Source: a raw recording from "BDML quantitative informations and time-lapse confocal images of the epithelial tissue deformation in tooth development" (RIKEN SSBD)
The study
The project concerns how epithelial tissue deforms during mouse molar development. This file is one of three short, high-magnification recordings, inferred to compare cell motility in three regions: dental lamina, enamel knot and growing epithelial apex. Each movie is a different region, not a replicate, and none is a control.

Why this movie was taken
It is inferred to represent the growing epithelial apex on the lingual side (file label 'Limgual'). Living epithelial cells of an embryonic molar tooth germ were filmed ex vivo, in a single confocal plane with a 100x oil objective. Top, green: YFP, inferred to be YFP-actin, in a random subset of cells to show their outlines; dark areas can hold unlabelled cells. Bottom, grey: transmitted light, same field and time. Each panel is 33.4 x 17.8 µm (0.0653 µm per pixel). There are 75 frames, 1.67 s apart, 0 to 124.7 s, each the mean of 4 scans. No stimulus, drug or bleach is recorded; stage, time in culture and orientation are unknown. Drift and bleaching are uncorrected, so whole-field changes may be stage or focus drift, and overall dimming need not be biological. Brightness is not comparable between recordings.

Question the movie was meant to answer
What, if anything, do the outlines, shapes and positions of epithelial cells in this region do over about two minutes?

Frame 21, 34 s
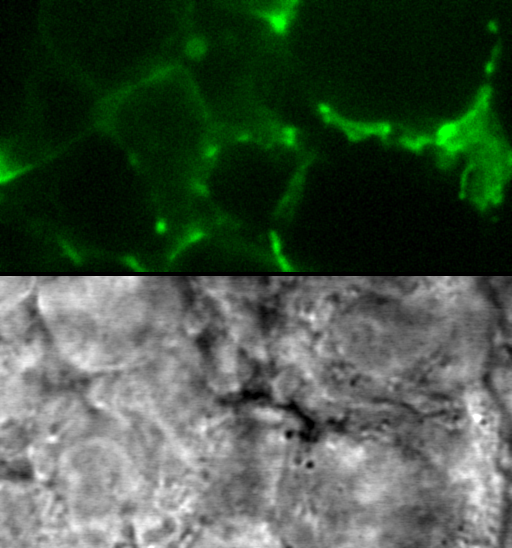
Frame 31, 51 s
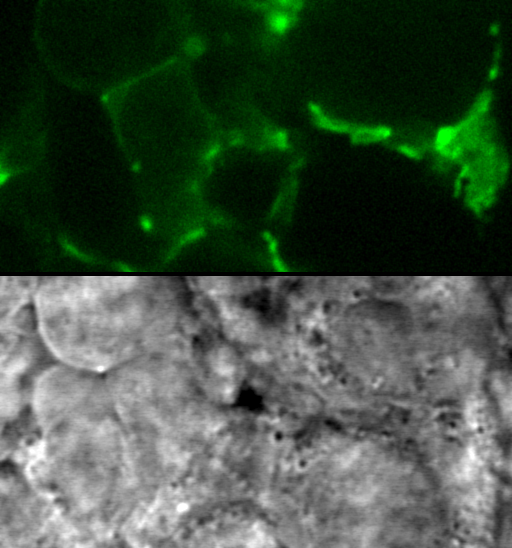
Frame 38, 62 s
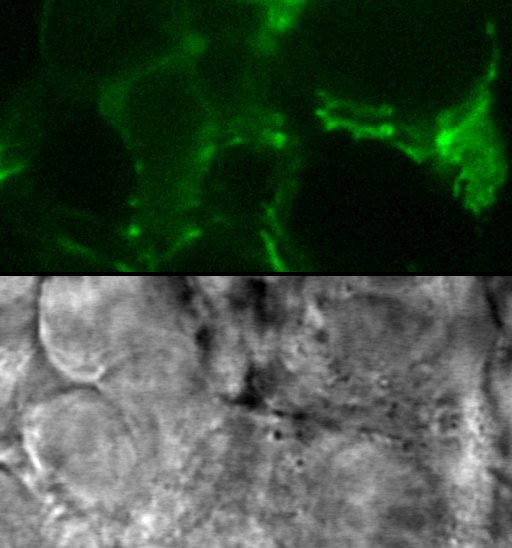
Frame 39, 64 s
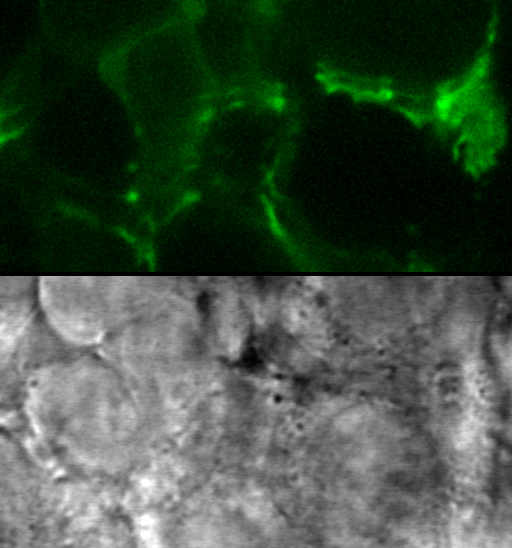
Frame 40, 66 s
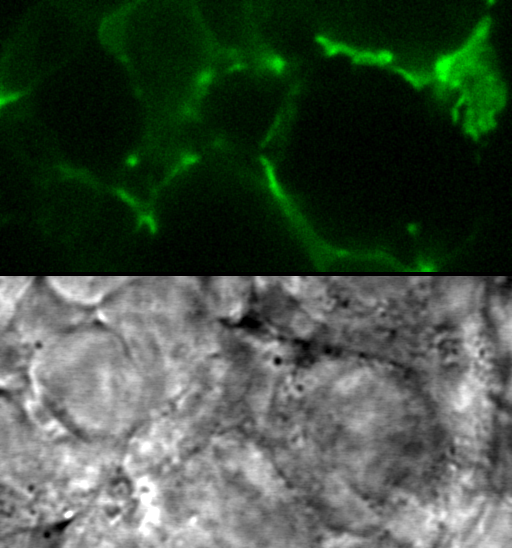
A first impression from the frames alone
The hooking finger encloses a growing dark bay, like a cup or socket. Frames: the finger is a near-straight rod at first, joins the lobe by about 32 s, bows into a cane by 39-45 s, and by 99-125 s is a C-shaped rim around an unlabelled bay roughly 1-1.5 µm wide. The notes follow the finger but not this enclosed space. Late on, another dark indentation opens between the bay and the process base. Inference: the bright cell may be curling a ruffle into a macropinocytic-type cup, or the large unlabelled cell may be pushing a blunt peg into it. The change builds up over two minutes rather than clearly reversing, unlike the contact swaps.

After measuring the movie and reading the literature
Actin finger bends beside an open notch
On one labelled cell in a mouse tooth germ, one finger-like actin strand bent from nearly straight to hooked in under two minutes, while the unlabelled notch beside it first shrank, then widened and stayed open, so it does not behave like a closing cup.

Three tests that would settle the cause, a z-stack, a neighbour membrane label and an extracellular tracer, cannot be run on this single-plane, one-colour movie. What follows is one finger on one cell; no such finger was seen in either of two other movies, which are different regions.

The hooking is real. The finger is nearly straight at frames 13-28 (median bend 1-9 degrees across nine measurement settings) and bent by 70-74 degrees at the end. It was not simply a rod at first: frames 1-5 are already bent 23-32 degrees, and the finger is then detached from its lobe in this plane.

The enclosed, growing bay is only partly right. The gap widens to 0.70 um from frame 19, but the dark area shrinks from about 1.6 um2 to 0.2-0.3 um2 by 60 s, then recovers to 0.5-0.8 um2. At the strictest threshold there is growth from frames 21-22, which favours the first reader, but the whole-movie trend is still not upward. Enclosure is not shown. Before frame 37 the mouth cannot be resolved as open or closed; later the exit becomes clearly darker and more open. The late second notch is a re-opening.

The bay and notch fall and rise together while the lobe's left half brightens and fades (rho -0.90 and -0.83). I infer that a sheet-like lobe entered and partly left this section, leaving a curved edge. This is weakened by adjoining, partly overlapping regions and by looser correlations after frame 40. Real in-plane buckling and slow drift through a fixed curved fold remain possible, because this field changes far more than the other movies.

A 73-pixel stage jump at frames 38-40 ghosts two averaged frames. It did not start the bend, which is above baseline by frames 33-37 and grows for a minute afterwards. Averaging over 1.67 s is too short to create a minute-long bend. Small early gaps are near the blur limit.

A macropinocytic cup is unlikely, since nothing closes and no vesicle is seen. A neighbour's peg is untested: the bay floor is at or near background, as fluid would also be.

The probable source, PMC5010284, already reports dynamic protrusions in the growing apex. Dynamic folds at epithelial junctions are known from PMC10173786. What remains new is a single measured bend and notch time course, a modest lead.

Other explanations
1. True in-plane bending or buckling of a filopodium/ridge, about 22%. For: smooth bend, robust in 9 settings. Against: detached and already bent at the start.
2. Peg of the unlabelled neighbour in a socket, about 8%. For: bay floor reaches local background after frame 41 in a fixed-row profile. Against: other measure leaves 7-13% of lobe signal; fluid or matrix would look the same; no peg border resolved in transmitted light.
3. Macropinocytic-type cup, about 3%. For: curved actin rim; strict-threshold area grows. Against: exit barrier falls with time, no vesicle, no tracer.
4. Mainly focus or stage artefact, about 7%. For: unstable field, 73-px jump, early gaps near blur limit. Against: bend is above its 1-9 deg baseline by frames 33-37, before the jump, and rises for 60 s after it. A gradual z-tilt or drift through a fixed curved fold is NOT excluded and overlaps the best reading.

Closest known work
PMC5010284 (opened, passages): probable source; dynamic protrusions in the same region; hook time course and notch not in the passages read.
PMC10173786 (opened, passages): nearest mechanism, dynamic lamellipodia-like Arp2/3- and WAVE-2-dependent folds at MDCK junctions; cultured monolayer, molecular tests absent here.
PMC8995095 (opened, passages): mosaic live imaging of lamellipodia-like lateral protrusions in chick neuroepithelium; different tissue.
PMC8042924 (opened, passages): 3D imaging of ruffles that buckle, form cups and close; optogenetic dorsal ruffles; closure seen there, not here.
PMC8960877 (abstract only): filopodia buckle and coil; in-plane rival.
PMC3946293 (abstract only): trans-endocytosis between endothelial cells; socket analogue with uptake shown.
Left as new: only the measured bend and notch time course of one finger.

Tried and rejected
Steady bay growth: rejected at all three thresholds over the whole movie, though growth after frame 40 is real in the box measure (0.75, 0.56, 0.41 at 35, 50, 65%). Closing cup: exit route opens with time. My earlier claim that the mouth was open throughout: withdrawn, unresolved before frame 37. Stage jump as sole cause: rejected. Averaging: each frame means 4 scans over 1.67 s; it ghosts frames 38-39 but cannot make a bend that builds over about 60 s. Display gamma was undone, but the depositor's contrast adjustment cannot be, so intensity fractions are relative. Skeleton length: discarded, broke on the beaded finger. Comparators: enamel-knot ring hole changes slowly, 1.84 to 2.35 um2; dental-lamina loop looks static but its area measure is unstable, 2.3-3.5 um2, and unused.

